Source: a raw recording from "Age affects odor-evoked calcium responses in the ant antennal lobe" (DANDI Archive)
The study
The authors use volumetric two-photon calcium imaging in living clonal raider ants (Ooceraea biroi) to ask whether odour coding in the antennal lobe differs between young, nurse-like ants (about two weeks old) and older, forager-like ants (about two months old).

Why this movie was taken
It is one of many recordings with five general odorants, two alarm pheromones or solvent; it was not chosen for what it shows. A 20-day-old worker from the young group receives 48% 4-methyl-3-heptanol (alarm pheromone, in paraffin oil), triggered from 2.4 to 7.4 s. GCaMP6s in Orco-positive olfactory sensory neurons reports calcium in their axons in the glomeruli. Right antennal lobe; nominally up is lateral and right is anterior, but the picture may be rotated or mirrored. Top row: mean of 4 planes 25-70 µm deep; bottom: 4 planes 85-130 µm deep. Left: fluorescence, contrast set separately per row. Right: dF/F against the first 3 volumes (dark grey none, brighter a rise, black a fall of 25% or more). 40 volumes, 1.21 s apart, 0-47.18 s; 0.385 µm per pixel. Only 8 of 33 planes are used, so some glomeruli are missed. Planes are aligned in x and y only; depth shifts can cause flicker or mottling, and bleaching is uncorrected.

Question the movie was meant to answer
Does calcium in the glomeruli change around the odour, and if so where, when, in which direction and for how long?

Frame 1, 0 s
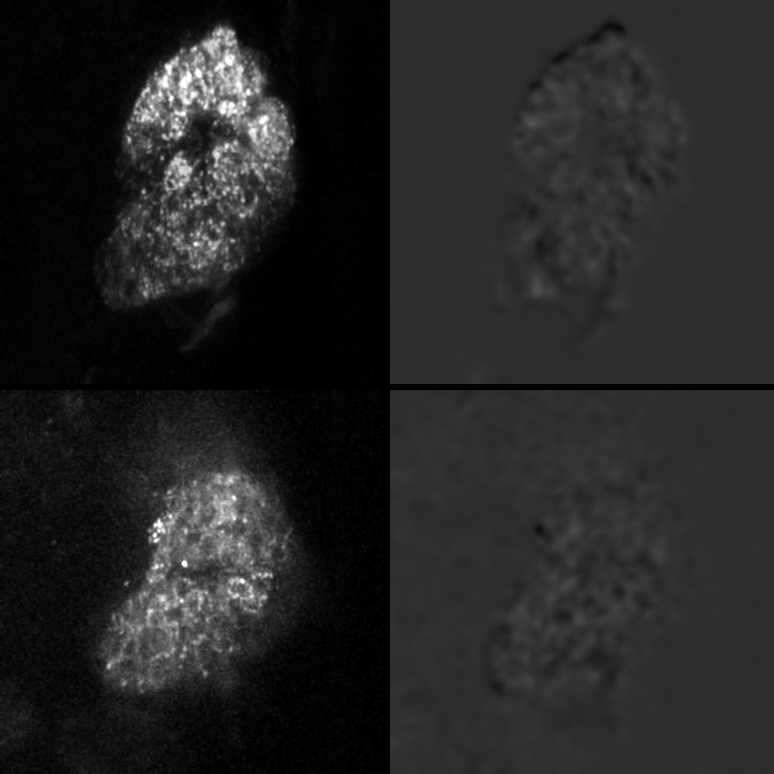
The antennal lobe is the ant's first olfactory relay. Sensory neurons in the antenna, most expressing one odorant receptor alongside the co-receptor Orco, send axons into the lobe, where in insects generally axons with the same receptor converge on one glomerulus. There they synapse onto projection neurons and local interneurons. Clonal raider ants have roughly 500 glomeruli. When odour opens the receptor channels, spikes reach the axon terminals and calcium enters to drive transmitter release; GCaMP6s reports that presynaptic step, while the downstream neurons stay unlabelled. The experiment asks which of these inputs a young worker's alarm pheromone engages, and for how long. Earlier work in this species found alarm pheromones activating only a few glomeruli.

The lobe is now at rest, 2.4 s before the odour. Labelled terminals fill both depth ranges as granular, rounded clusters packed around a darker core, probably neuropil with few sensory axons; a faint strand outside the lobe may be an axon bundle. Brightness differences between clusters mix reporter expression, axon density and resting calcium, so they do not rank activity. In dF/F, no glomerulus stands out as a coherent unit: this volume is part of its own baseline, and the fine mottling and dark lateral rim fit slight tissue movement better than calcium change.

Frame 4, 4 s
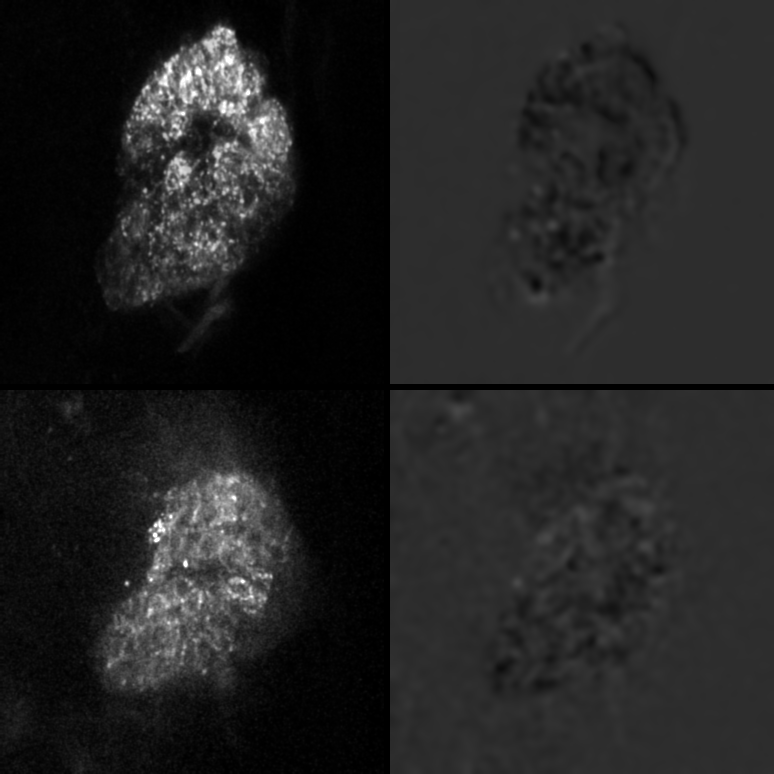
About 1.2 s after the odour trigger, no glomerulus among those sampled shows a clear calcium rise. Receptor channels open within milliseconds of odour contact and GCaMP6s usually reports strong spiking within a few hundred milliseconds. Either the pheromone has barely reached the antenna, since vapour takes time to travel from the valve, or the axons it engages are few and lie in planes not shown.

The terminals instead dim slightly and patchily at both depths, most clearly in the nominally medial part of the shallower lobe. I would not call this inhibition by odour. The same medial region darkened at 1 s, before the trigger, and partly recovered at 2 s, and the paired light and dark edges now along the lobe margin and outer strand point to tissue movement. Bleaching may add to the broader dimming. Real suppression of resting calcium should persist in the same whole glomeruli across the coming volumes.

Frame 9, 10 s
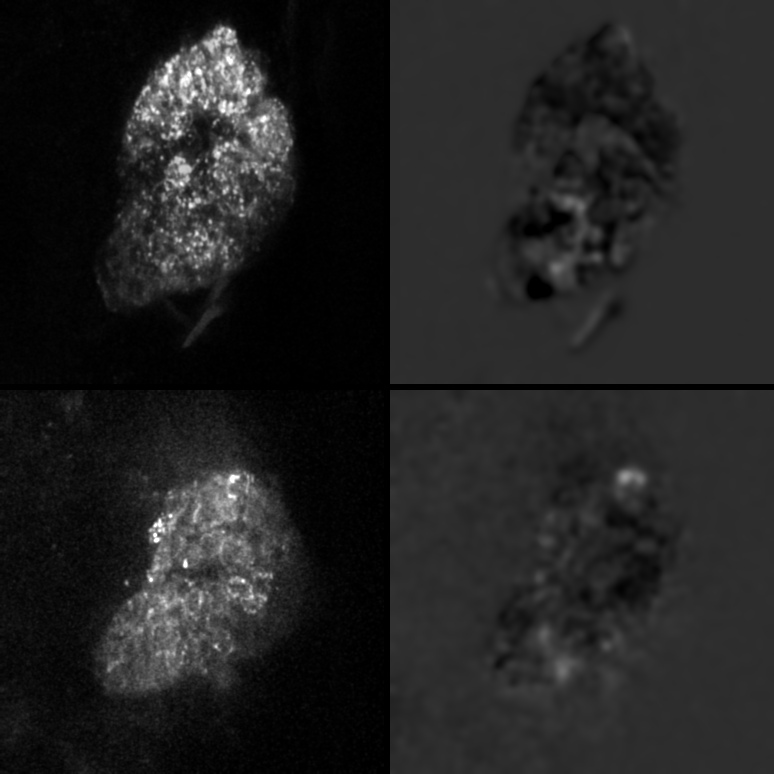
Sensory axons in what is probably one glomerulus, or a tight pair, at the lateral edge of the deeper lobe have taken up calcium, the first clear rise after the pheromone. It is faint at 5 s, clear by 6 s and peaks at 7 s, just before the valve closes, with fluorescence averaging roughly 40% above baseline; at 8-10 s it holds only slightly lower. It begins 1-2.5 s after the trigger, so the silence at 4 s probably reflected vapour travel. The terminals form a bright, open curve, perhaps because the axons fill mainly the glomerulus's rim.

Calcium remains high about 2 s after the valve closed. Lingering odour, continued firing or slow GCaMP6s decay could each sustain it. A response this confined fits sparse alarm coding.

The medial end of the lobe brightens at both depths at 10 s, having been near baseline at 8 s, but in the shallower lobe this comes with sharply paired bright and dark patches, so tissue movement must contribute and one volume cannot separate the two. The shallower medial dimming deepened from 5 to 7 s, then lifted within one volume, which fits movement better than odour inhibition. The deeper anterior flank darkens from 5 s without clear glomerular borders; suppression remains unproven.

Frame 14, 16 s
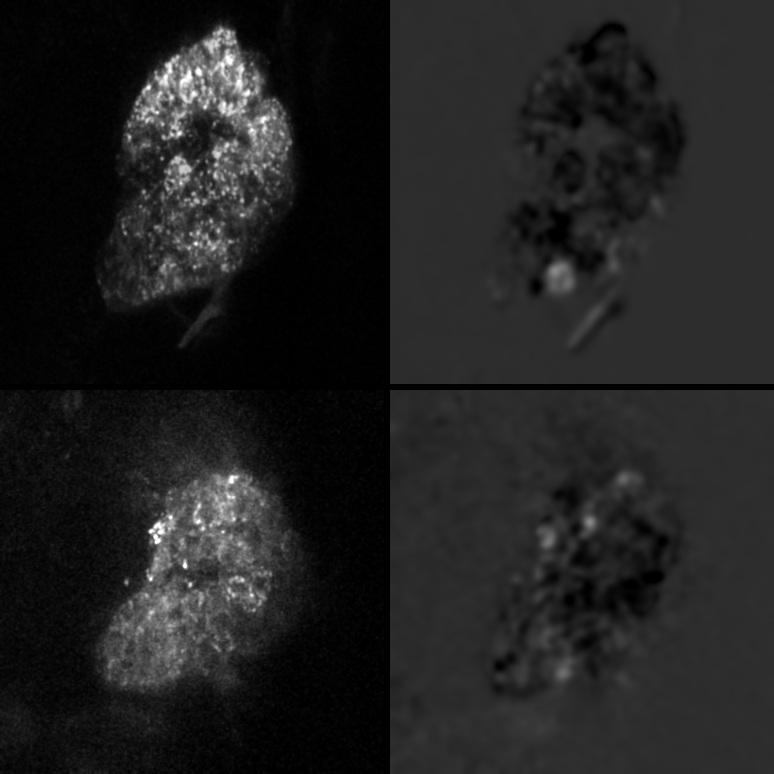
The sensory axons in the lateral glomerulus hold their calcium until 12 s, nearly 5 s after the valve closed, then lose it: the signal drops at 13 s and is a little over a third of its 7 s peak at 16 s. So long a plateau probably reflects more than GCaMP6s decay, such as lingering pheromone or firing that outlasts the valve.

A second glomerulus at the medial end of the lobe has probably joined the response. A compact patch in the shallower lobe rises from 10 s, is strongest near 12 s, rounds up by 13 s and still holds at 16 s; the deeper medial rise lies at almost the same place, so one glomerulus may span both depths. In another recording of this ant with the same pheromone, the same site rises at both depths and again first at 10 s, but it does not rise with ethylpyrazine. That repeat favours odour-driven axons over a chance burst. With vapour travel, the start falls near odour offset at the antenna, so these axons may respond slowly or to offset. A tissue shift triggered by the odour cannot be excluded.

Between the core and the lateral glomerulus, a few deeper terminals brighten sharply from 15 s, reaching about half above baseline by 16 s. They begin late and could be firing or a process moving into the sampled depth. The broader dimming remains patchy, so suppression is still unproven.

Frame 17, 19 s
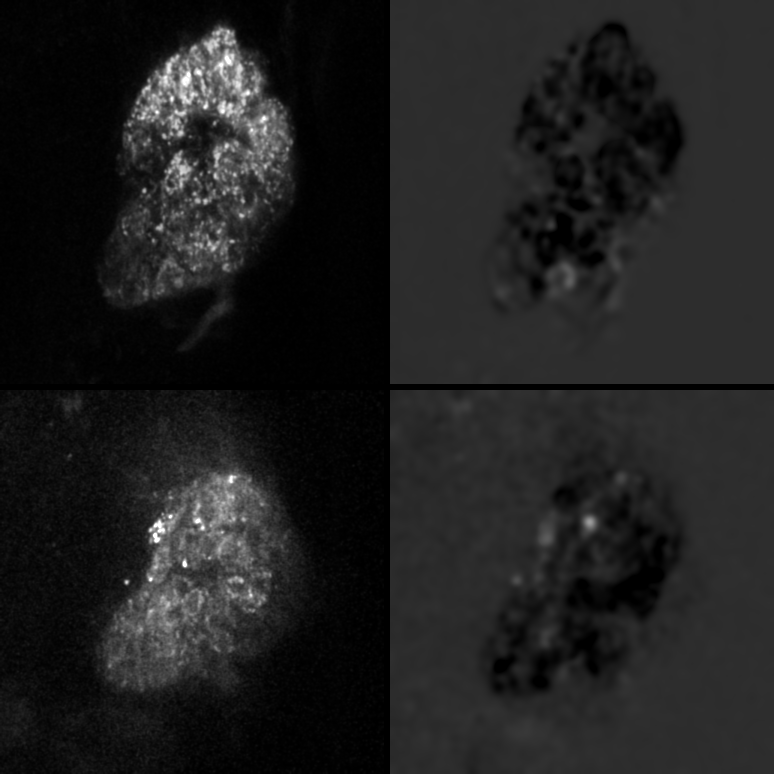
Sensory axons in the lateral glomerulus are nearly back to resting calcium. Their remnant lingers through 18 s and is barely above baseline at 19 s, about 12 s after the valve closed, although it still stands out from the dimmer lobe around it, so bleaching may hide a little remaining calcium. Firing in this input has probably largely subsided.

The medial glomerulus is also losing its signal. Its shallower patch stays bright until 18 s, then thins to a broken ring at 19 s; its deeper part fades at 17 s, flares at 18 s and is gone at 19 s. Losing such a signal within one 1.2 s volume is fast for GCaMP6s, and the whole deeper lobe brightens briefly at 18 s, so a depth shift probably shaped the flare and the abrupt loss. The rise before it, held for about 8 s and repeated in this ant's other recording of the pheromone, still fits a late odour response.

The terminals between the core and the lateral glomerulus now give the strongest deeper signal, some 60% above baseline at 17-19 s. A compact spot outlasting the lateral response is unlikely to be the same input; spontaneous firing or a process drifting into the sampled depth are both possible.

Dimming spreads at both depths. The deeper anterior flank stays dark throughout, but movement and bleaching could explain this without suppressed firing.

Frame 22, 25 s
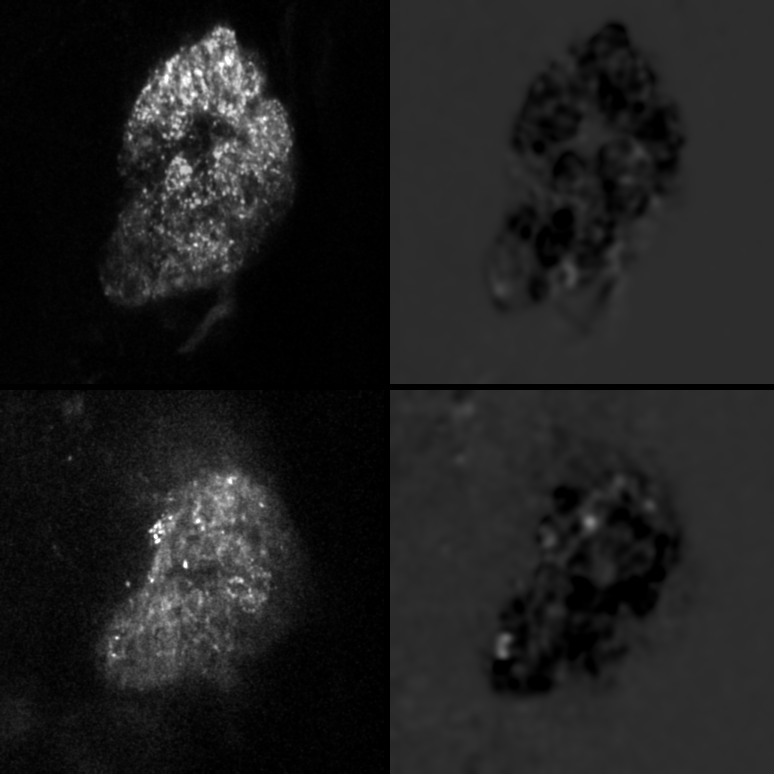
Sensory axons in a small posterior, medial part of the deeper lobe now carry a new rise, probably in part of one glomerulus. It is at most faint at 22 s, visible by 23 s and strongest at 24-25 s, when a few bright terminals also stand out in raw fluorescence. Beginning about 15 s after the valve closed, it is unlikely to be a direct pheromone response. Spontaneous firing could build calcium over several volumes like this, but a depth shift could bring the same bright terminals into view; whether it decays as one unit will help.

The terminals between the core and the lateral glomerulus remain the strongest deeper signal, still about half above baseline. No odour-driven burst would normally be held this long by GCaMP6s decay alone, so these axons either keep firing or have shifted into the sampled depth.

At the pheromone-driven lateral site a single small spot brightens again weakly at 22-24 s and is fading at 25 s. This coincides with lobe-wide dimming, so movement is likelier than a second phase of firing. The shallower medial ring flickers and weakens without a new rise.

Dimming deepens at both depths at 22-23 s, then partly reverses. Bleaching cannot reverse so quickly, so movement probably drives this swing. The deeper anterior flank stays dark throughout, still without clear glomerular borders.

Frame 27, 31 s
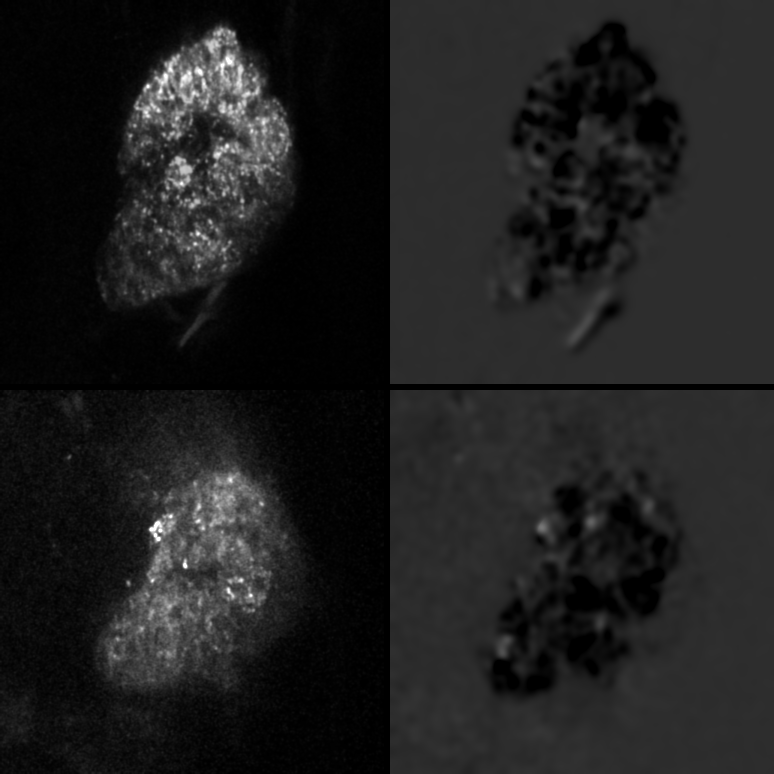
Sensory axons in the posterior medial part of the deeper lobe do not return cleanly to rest. Their patch dips at 28 s, recovers at 29 s and still has about half its 25 s strength at 31 s. A burst being cleared would decline more smoothly, so flickering of this kind favours bright terminals moving in and out of the sampled depth, though repeated firing remains possible.

The terminals between the core and the lateral glomerulus decline slowly, to about a third above baseline. A fall spread over so many volumes is far slower than GCaMP6s decay and would fit waning firing or a gradual depth drift.

A compact cluster of terminals on the deeper posterior edge brightens again at 30-31 s, after weaker rises at this edge at 11 and 16-21 s. Some 23 s after the valve closed, a direct odour response is unlikely; these terminals are already among the brightest in the lobe, so a small displacement could produce it.

The outer strand shifts at 28 s, returns at 29 s and shifts again at 30-31 s. The deeper anterior flank stays about a fifth below baseline, with only small breaks in the dark band that follow lobe-wide swings, so it still does not distinguish suppression from movement and bleaching. The lateral, pheromone-driven glomerulus does not reactivate.

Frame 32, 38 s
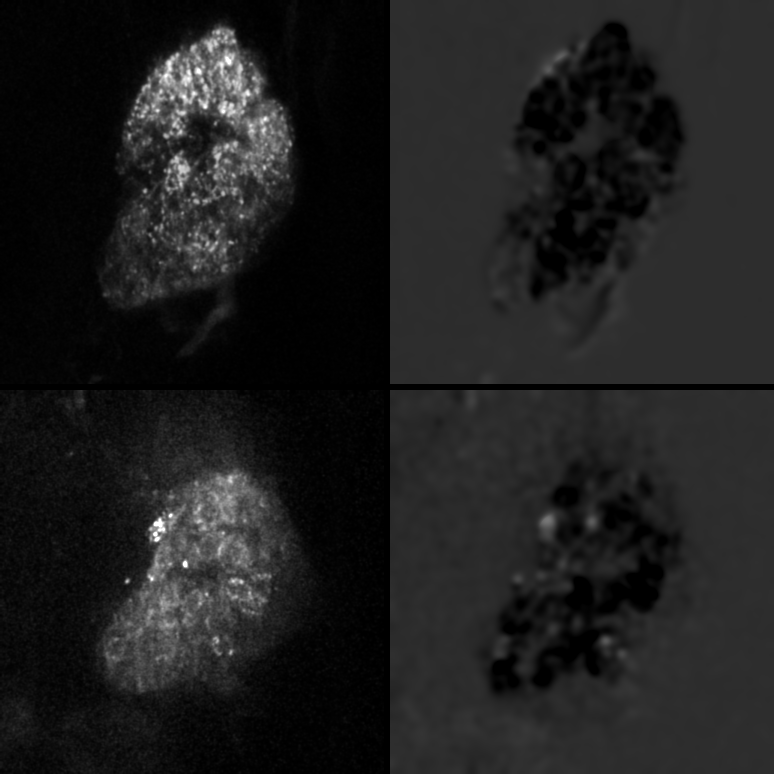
The pheromone-driven lateral glomerulus stays at or below baseline 30 s after the valve closed, so the alarm input shows no second phase of firing in these planes.

At the medial side of the deeper lobe, a small ring of terminals stands out from about 34 s, is clear by 35 s and is still open and distinct at 38 s. It probably outlines one glomerulus whose axons end mainly at its rim. Parts of the same rim were already visible at 10-12 s and nearly vanished in between, and its dF/F barely exceeds baseline, so a depth shift that brings the rim into view is likelier than new firing.

The bright cluster on the posterior edge remains raised from 31 s, weaker at 33 s. This outlasts a brief burst, but slow displacement of such bright terminals could also sustain it. The posterior medial patch flickers, weak at 34-35 s, plain again at 36 s and weak at 38 s. The terminals between the core and the lateral glomerulus keep fading, to about a quarter above baseline.

The lobe's dimming deepens at 33 s, eases and deepens again in the shallower part at 38 s while the outer strand shifts, so these swings probably reflect movement. The deeper anterior flank remains dark, still unproven as suppression.

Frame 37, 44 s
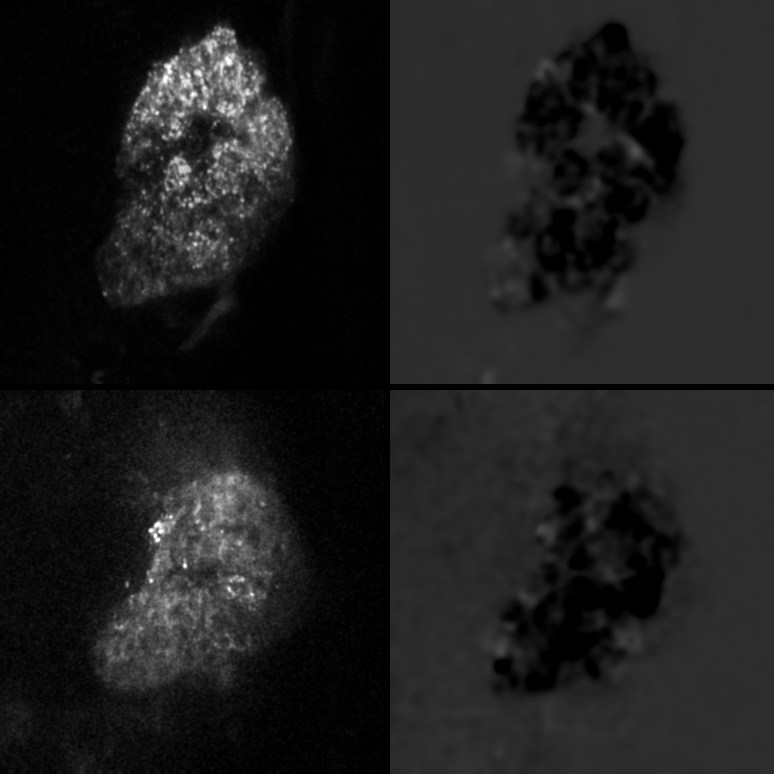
Most of the late rises in the deeper lobe are subsiding, and the pheromone-driven lateral glomerulus stays quiet to 36 s after the valve closed. For this input, that leaves a single main calcium transient in these planes. The terminals between the core and the lateral glomerulus have come back close to baseline by 43 s, a decline drawn out over about 20 s.

The terminals on the posterior edge stay raised through 40 s, weaken at 41-42 s and are nearly back to baseline at 44 s. The posterior medial patch does not follow them: it keeps flickering above its dimmed surroundings, which suits a steady depth offset better than a burst. The medial ring loses contrast after 40 s while the outlines of neighbouring glomeruli appear beside it at 42 s. Several outlines coming into view together, with a diffuse brightening, point to depth drift rather than firing in one receptor class.

In the shallower lobe, the oblique band beside the core, already visible at 35-36 s, brightens again from 41 s as the adjoining anterior flank darkens. The outer strand brightens at 39 s and fades over the next two volumes, so displacement is likelier than excitation beside inhibition. Dimming now merges across much of the deeper lobe, crossing glomerular borders, as movement plus bleaching would produce; suppression remains unproven.

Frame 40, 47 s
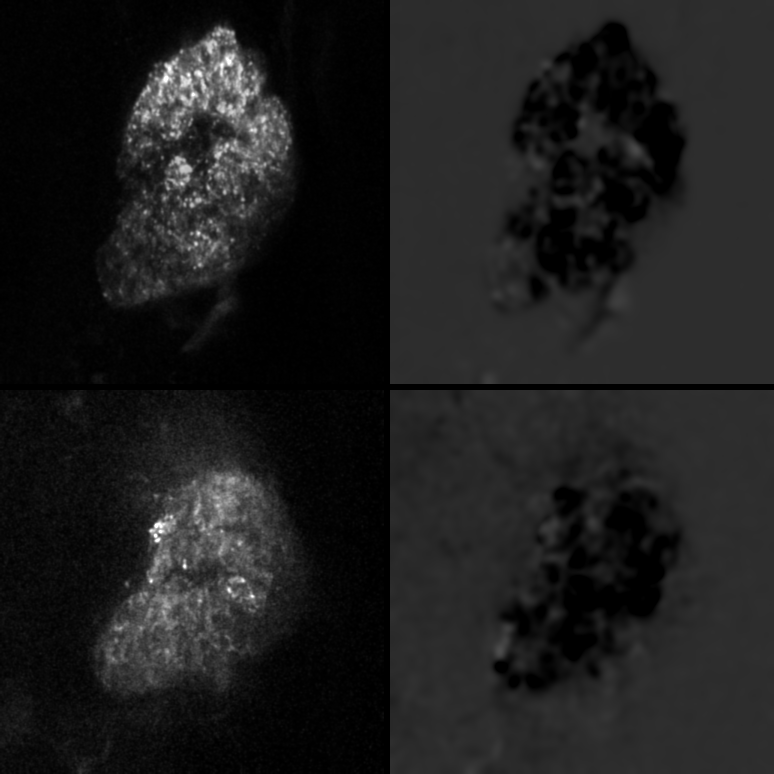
The lateral sensory axons that rose first after the pheromone stay quiet in the deeper lobe to the end, almost 40 s after the valve closed. The medial ring's surroundings fade further and the posterior edge remains close to baseline, while the posterior medial patch still persists above its dimmed surroundings.

Dimming spreads across both depths at 46 s, while the shallower oblique band nearly vanishes; by 47 s the earlier pattern largely returns, band included. Many glomeruli changing together and reversing within one volume, as the outer strand changes too, strengthens the case for movement over firing. The deeper anterior flank ends dark, but with this movement and bleaching it cannot show suppression.

In these planes, then, two sites follow the odour. A lateral glomerulus, or tight pair, rises 1-2.5 s after the trigger and has mostly cleared by 19 s. A medial glomerulus rises from about 10 s and fades after 18 s. This ant's other recording of the same pheromone repeats the medial rise at the same site and time but not the lateral one, so each is probable rather than proven. Two sites still fit sparse coding, but missed planes and movement leave the full response open.

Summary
Each olfactory sensory neuron turns odour binding into spikes, which let calcium into its axon terminals and release transmitter onto antennal lobe neurons. GCaMP6s reports this presynaptic calcium. In insects generally, axons sharing a receptor converge on one glomerulus, so the active glomeruli indicate which receptors the odour engages.

Before the trigger at 2.4 s, and still at 4 s, no glomerulus stood out. Axons in one glomerulus, or a tight pair, at the lateral edge of the deeper lobe then took up calcium: faintly at 5 s, clearly at 6 s, peaking at 7 s at roughly 40% above baseline. They held most of it to 12 s, kept a little over a third at 16 s and were barely above baseline at 19 s. A second site, at the medial end and at both depths, rose from 10 s, held to 18 s and then faded.

Later rises were less tied to the odour: a few terminals between the core and the lateral glomerulus from 15 s to about 40 s, a posterior medial patch flickering from 23 s to the end, and terminals on the posterior edge mainly at 30-41 s. They could be spontaneous firing or depth shifts. Dimming crossed glomerular borders and partly reversed within single volumes, so movement and bleaching probably explain much of it.

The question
Partly answered. Calcium rises after odour onset in one lateral glomerulus, or a tight pair, in the deeper planes, beginning 1-2.5 s after the trigger, outlasting valve closure at 7.4 s and nearly gone by 19 s. It probably also rises in a medial glomerulus, from about 10 to 18 s. The 0, 4, 6, 10, 16 and 19 s frames show this sequence; among those shown again, compare 0, 10 and 16 s.

Another recording of the same ant and pheromone repeats the medial rise at the same site and time, while one with ethylpyrazine does not. The lateral rise does not recur in that repeat, although similar tissue is in view, so it may vary between trials or with small differences in depth. No decrease can be called suppression. Without a solvent control, and with 25 of 33 planes unused, the full response, its specificity and any effect of age remain open.

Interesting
1. The medial axons begin to rise about 2 s after the valve closes, in both recordings of this pheromone. They may respond slowly, or to odour offset, and so carry different timing from the lateral input. I am moderately confident that the rise follows the odour, less that it is neural rather than a tissue shift triggered by it. Longer and shorter pulses, with a calcium-insensitive reference, would test this.

2. The lateral axons hold calcium for nearly 5 s after the valve closes. Prolonged firing could extend the alarm signal, but lingering vapour is equally plausible. I am confident of the persistence, not its cause. Measuring vapour at the antenna with a photoionisation detector while recording sensilla would separate them.

3. The lateral terminals form an open curve, the medial patch thins to a ring, and a ring of terminals stands out in the deeper lobe at 35-40 s. Sensory axons may end mainly at the glomerular rim, leaving the centre to other neurites. I am moderately confident of the rings as anatomy, and they need not be active to be seen. High-resolution stacks with synaptic and projection neuron labels would test this.

